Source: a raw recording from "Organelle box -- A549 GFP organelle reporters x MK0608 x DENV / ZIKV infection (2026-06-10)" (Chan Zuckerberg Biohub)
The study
Live A549 human lung adenocarcinoma cells carrying one GFP organelle marker and one mCherry virus reporter are filmed with or without dengue or Zika virus, in the antiviral MK-0608 (blocks viral genome replication) or its solvent DMSO. The collection allows organelles and reporter to be compared across these arms.

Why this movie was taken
It is one field of the dengue-infected, DMSO arm (well C2, 16 fields, which may overlap); nobody chose it for what it shows. Top left: GFP-TOMM20, mitochondrial outer membrane (maximum projection, which may not span the whole cell depth). Top right: label-free phase, one plane. Bottom left: mCherry pAL40, a dengue infection sensor; from general knowledge, such sensors are anchored in the endoplasmic reticulum and enter the nucleus when cut by the viral protease. Bottom right: merge, GFP green, mCherry magenta. Spinning-disk confocal, 0.352 µm per pixel, four frames at 0, 6, 12 and 18 h after the first; virus was added a few hours before filming, dose not given. Cells can move, divide or detach unseen between frames. Contrast is fixed, gamma 0.7; the brightest parts can saturate. No bleaching, drift or focus correction was added.

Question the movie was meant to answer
Do the sensor's distribution, the mitochondria and the cells' shape or number change over 18 h, and if so when and in which cells?

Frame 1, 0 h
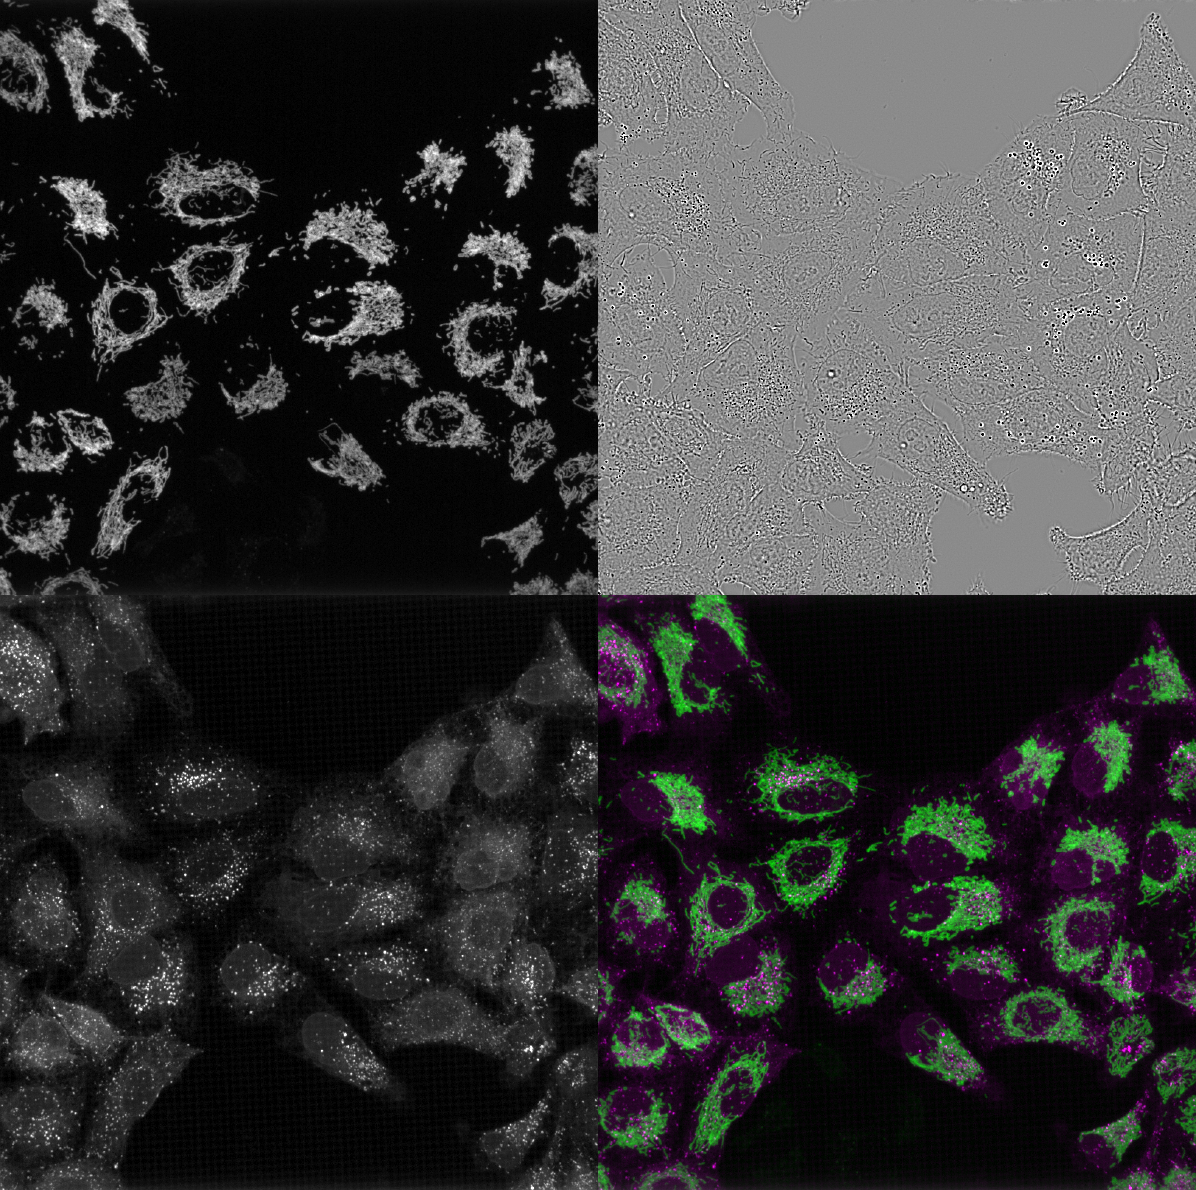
These are A549 lung epithelial cells, spread as a patchy sheet, at the start of a possible dengue infection. Dengue enters by endocytosis, translates its genome at the endoplasmic reticulum (ER), and replicates in remodelled ER membranes. Its NS2B-NS3 protease should cut the ER-anchored pAL40 sensor, sending mCherry into the nucleus, as a similar ER-anchored sensor does in dengue-infected cells (PMC9640912). In A549 cells dengue protease can also cut mitofusins and impair mitochondrial fusion (PMC4696832), which GFP-TOMM20 may reveal as shorter mitochondria. DMSO should leave replication unblocked.

For now the cells look healthy: phase shows them flat and attached, with none clearly rounded. Their mitochondria form dense, mostly filamentous networks, some ringing the nucleus and many massed on one side of it, probably around the microtubule-organizing centre. A patch of cells along the lower edge carries almost no GFP-TOMM20 and no detectable sensor, so infection there cannot be scored. Several cells hold clusters of refractile granules, possibly lipid droplets or vesicles.

The sensor is spread weakly through the cytoplasm, outlines some nuclei as expected of an ER-linked protein, and gathers in puncta, often among the perinuclear mitochondria; these may be lysosomes holding acid-resistant mCherry, or sensor aggregates. Many nuclei show a faint, smooth signal, in places above the surrounding cytoplasm. Uninfected cells show similar faint nuclear signal, so this is probably baseline leak or out-of-focus light. Most nuclei are oval, but at least one on the right is already two-lobed.

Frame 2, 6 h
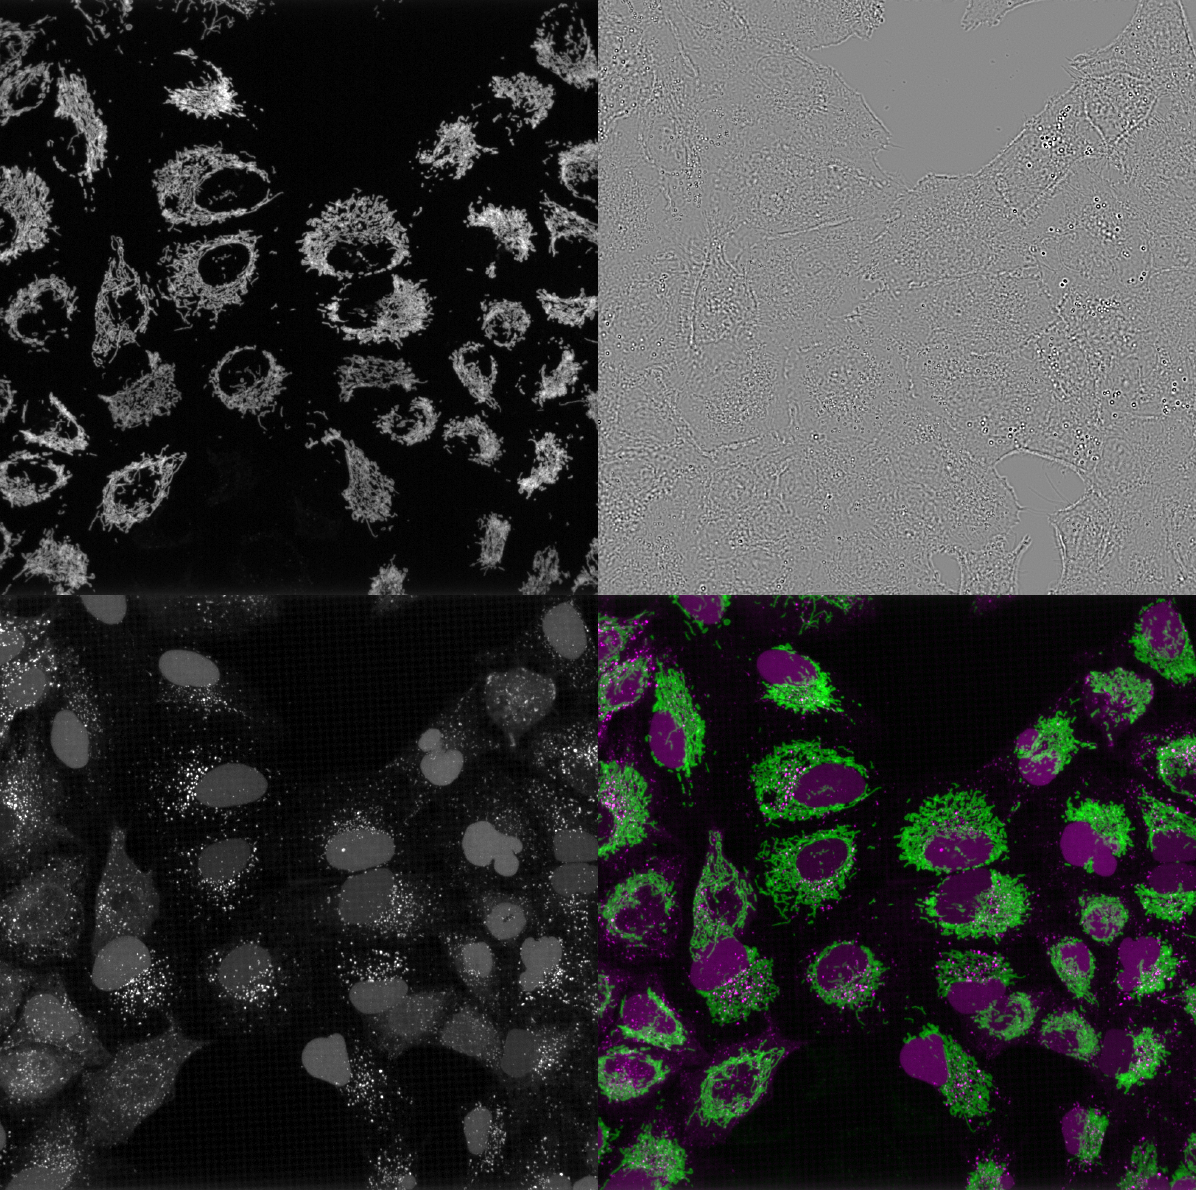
Dengue protease is now probably active in most of these cells. Many nuclei have filled with smooth mCherry well above the surrounding cytoplasm, whose diffuse signal has dropped, as expected if NS2B-NS3 cuts pAL40 off the ER; in one recognisable cell the nuclear signal has roughly tripled. Uninfected DMSO fields show no such filling over the same interval, and MK-0608-treated infected fields show almost none yet. Because NS2B-NS3 comes from translated viral RNA, this suggests that entry and translation have succeeded. The puncta persist beside the nuclei, so that pool is probably not released by cleavage.

The response is uneven: several cells on the left and lower left, two small neighbours on the lower right and one at the upper right still hold sensor in the cytoplasm, perhaps infected later or not at all. Some filled nuclei are lobed or indented, one facing its mitochondrial mass, possibly pressed by a perinuclear organelle cluster. Not all of this shape is new, since one of the lobed right-hand nuclei was already two-lobed at the start.

Mitochondria remain mostly filamentous, without widespread fragmentation, though some networks have spread around the nucleus. Cells have advanced into the gaps without obvious rounding; open area fell from about 17% to 9% of the field. On the right, pairs of smaller cells stand where single larger ones were, so divisions probably occurred unseen.

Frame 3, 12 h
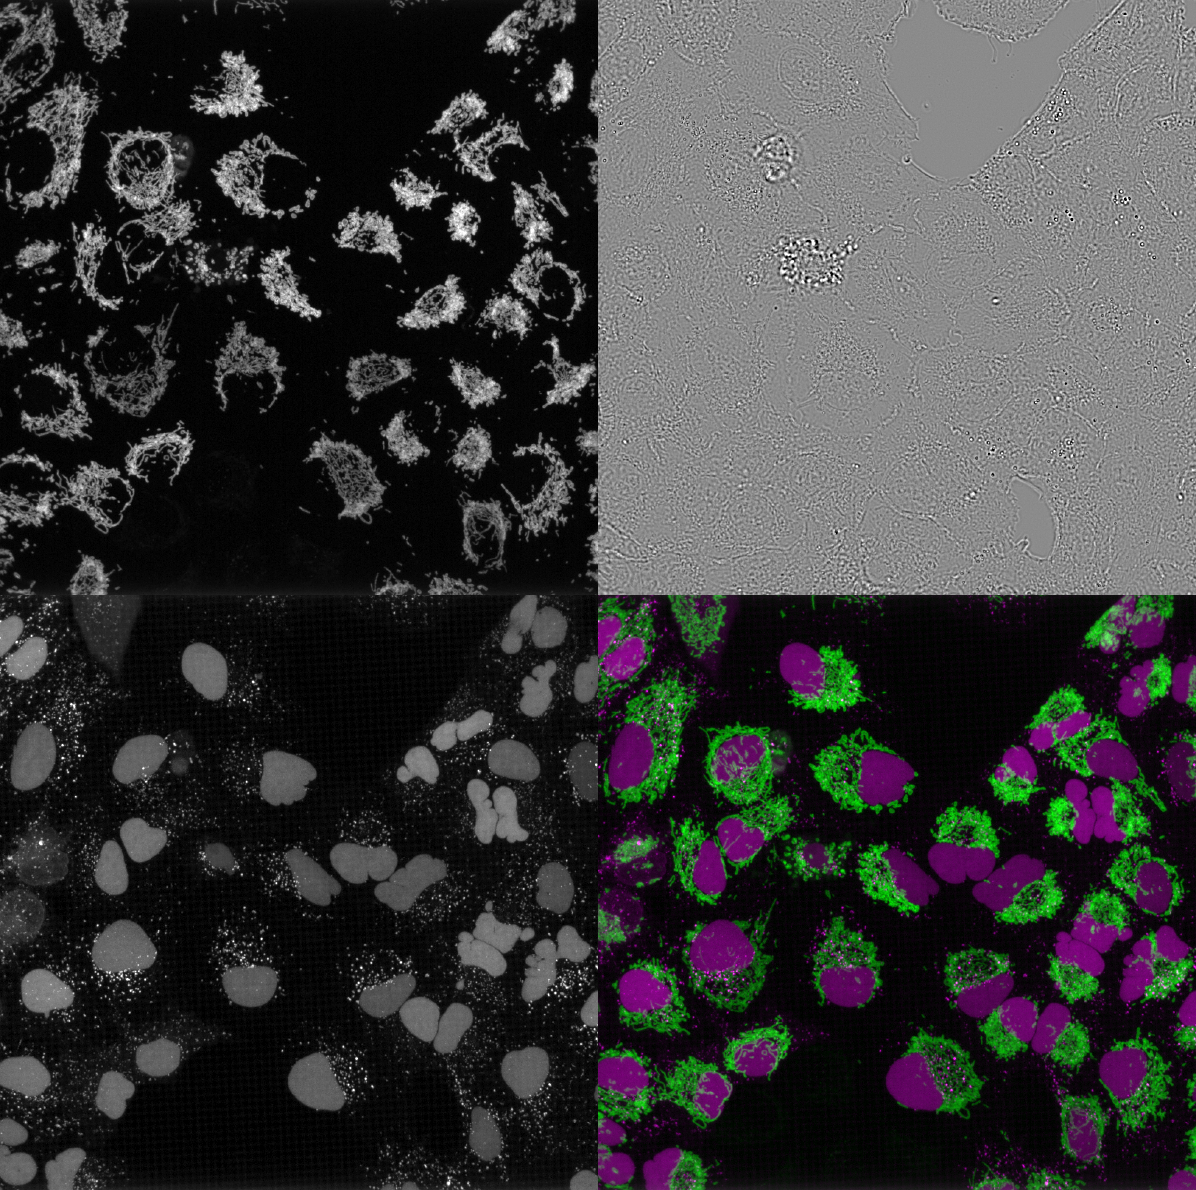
Protease activity has probably now spread to almost every cell that carries the sensor. Most cells that lagged in the lower left and lower right have filled their nuclei and lost most of their cytoplasmic mCherry, so they were late rather than resistant. Two cells at the left edge and one at the upper left still hold diffuse sensor in the cytoplasm. The puncta are about as numerous as before but somewhat dimmer in total, perhaps through turnover of the uncleaved pool as new sensor is cut.

Many nuclei are now lobed or notched, some with small fragments beside them, and mitochondria are packed against the indented side, in some cells around a small mitochondria-free centre. In Zika infection the remodelled ER gathers into one compartment beside the nucleus and bends it into a bean shape, and dengue builds a similar compartment (PMC8699624), so this is a plausible cause, though no marker shows it. Uninfected cells have occasional lobed nuclei too, but fewer and less deeply cut.

Mitochondrial networks keep about the same spread and are still largely tubular. The exception is a granular, refractile cell with a shrunken nucleus and fragmented mitochondria, probably dying; a second refractile body beside a neighbour holds a small mCherry sphere and hazy GFP, so it is probably the remains of another dead cell. Close pairs of matching nuclei suggest that division continued unseen.

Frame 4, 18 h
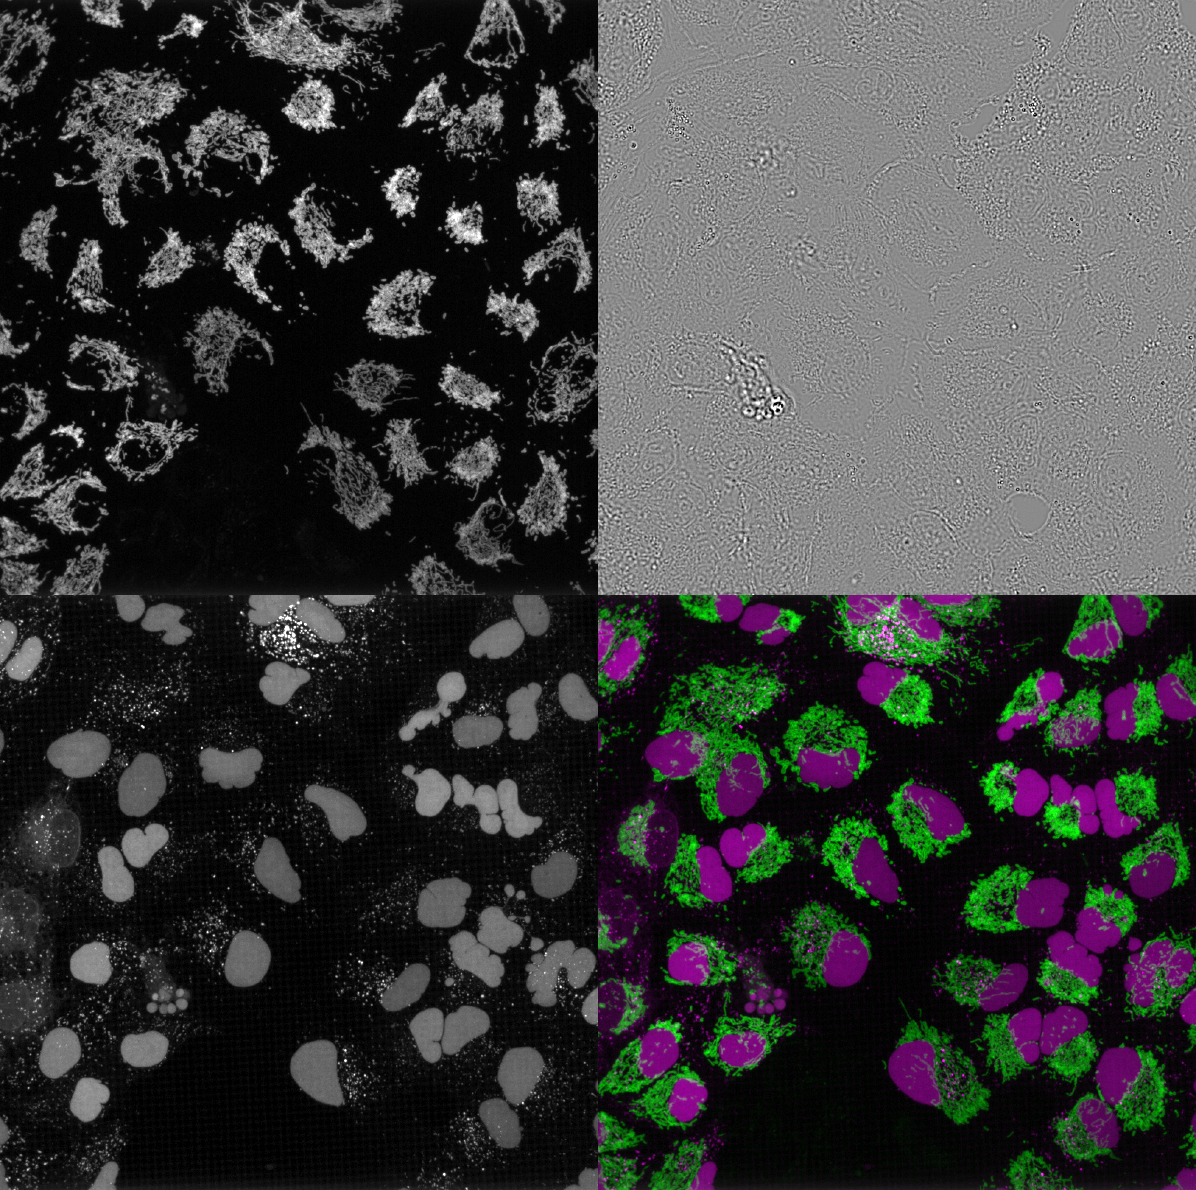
Cut sensor is still building up in the nuclei, so protease is probably still acting on newly made pAL40. Every nucleus that could be matched across this interval is brighter, typically by a tenth or a little more. Many nuclei are deeply indented or split into lobes, especially among the crowded cells on the right, where one has become a horseshoe and small nuclear fragments still sit beside others. Rounded mitochondrial masses fill the hollows, consistent with a perinuclear organelle cluster pressing on the nucleus, though faulty division could also produce lobes and fragments.

Three cells at the left edge keep diffuse sensor in the cytoplasm, one with a faint nuclear rim, so they are probably uninfected or have little protease. No such cell remains at the upper left; it may have converted or moved away.

Another cell has died: refractile debris on the lower left holds a cluster of mCherry spheres and almost no GFP-TOMM20, suggesting apoptotic nuclear fragmentation. It may be the large cell previously there. The earlier dying cell has nearly disappeared.

Surviving cells keep tubular mitochondria and have closed nearly all the gaps. Death remains sporadic, and refractile debris also appears in uninfected cells, so these deaths cannot be attributed to dengue.

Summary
Dengue translates its RNA at the ER, and its protease should cut pAL40 there, freeing mCherry to enter the nucleus. At 0 h, most A549 cells held weak cytoplasmic sensor and puncta, with faint nuclear signal like that of uninfected cells. By 6 h, many nuclei had filled while diffuse cytoplasmic signal fell, so protease was probably active. By 12 h, most lagging cells had followed; at 18 h, filled nuclei were still brightening, and three left-edge cells kept cytoplasmic sensor.

Nuclei became lobed, a few by 6 h and many by 12–18 h, with mitochondria filling the hollows. An ER replication compartment beside the nucleus could cause this, as in Zika infection (PMC8699624), but no marker shows it. Mitochondria stayed mostly tubular. Cells kept closing the gaps and probably dividing, while two or three probably died: one granular with fragmented mitochondria and one already reduced to remains at 12 h, another leaving mCherry spheres at 18 h.

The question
This movie answers the sensor part well. Filled nuclei appear between 0 and 6 h, most laggards convert by 12 h, and left-edge cells hold out through 18 h. Two uninfected DMSO fields show no nuclear filling over 18 h, and two MK-0608-treated infected fields show it later and less, so the relocation can be tied to infection; these are few fields, one well per arm. Mitochondria show no clear change: networks lay on one side of many nuclei from the start, as in uninfected cells, and neither their spread nor the share of short fragments changes beyond control levels. Nuclei deform increasingly from 6 h, most strongly in the crowded right-hand cells, but at least one was lobed at 0 h and uninfected cells show milder lobing, so only the excess may be viral. Reporter-positive cells appear more numerous by 18 h, despite sporadic death, but migration also contributes. Six-hour gaps prevent secure tracking and exact timing. Cells lacking both markers, including a patch at the lower edge, cannot be scored.

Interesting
1. Left-edge cells keep cytoplasmic sensor beside converted neighbours. They may have escaped infection, limited it through interferon, or carry sensor that is cut poorly. The holdout is clear at 12–18 h; its cause is unknown. Staining for NS3, double-stranded RNA and interferon-induced proteins would separate these.

2. The sensor still relocates in MK-0608-treated infected cells, but roughly 6 h later and in fewer cells. Incoming genomes may yield some protease before replication, or the block may be incomplete. Confidence is good for the delay in the two fields seen, low for the cause. Measuring NS3 and viral RNA over time in both arms would test this.

3. Close pairs of sensor-filled nuclei suggest that cells divide around the time of infection, and some lobes and fragments could come from faulty mitosis rather than organelle pressure; lobes present at 0 h and in uninfected cells support a partly non-viral origin. Confidence is moderate for division, low for faulty mitosis. Imaging every few minutes with a histone marker, plus lamin and NS3 or double-stranded RNA staining, would distinguish them.

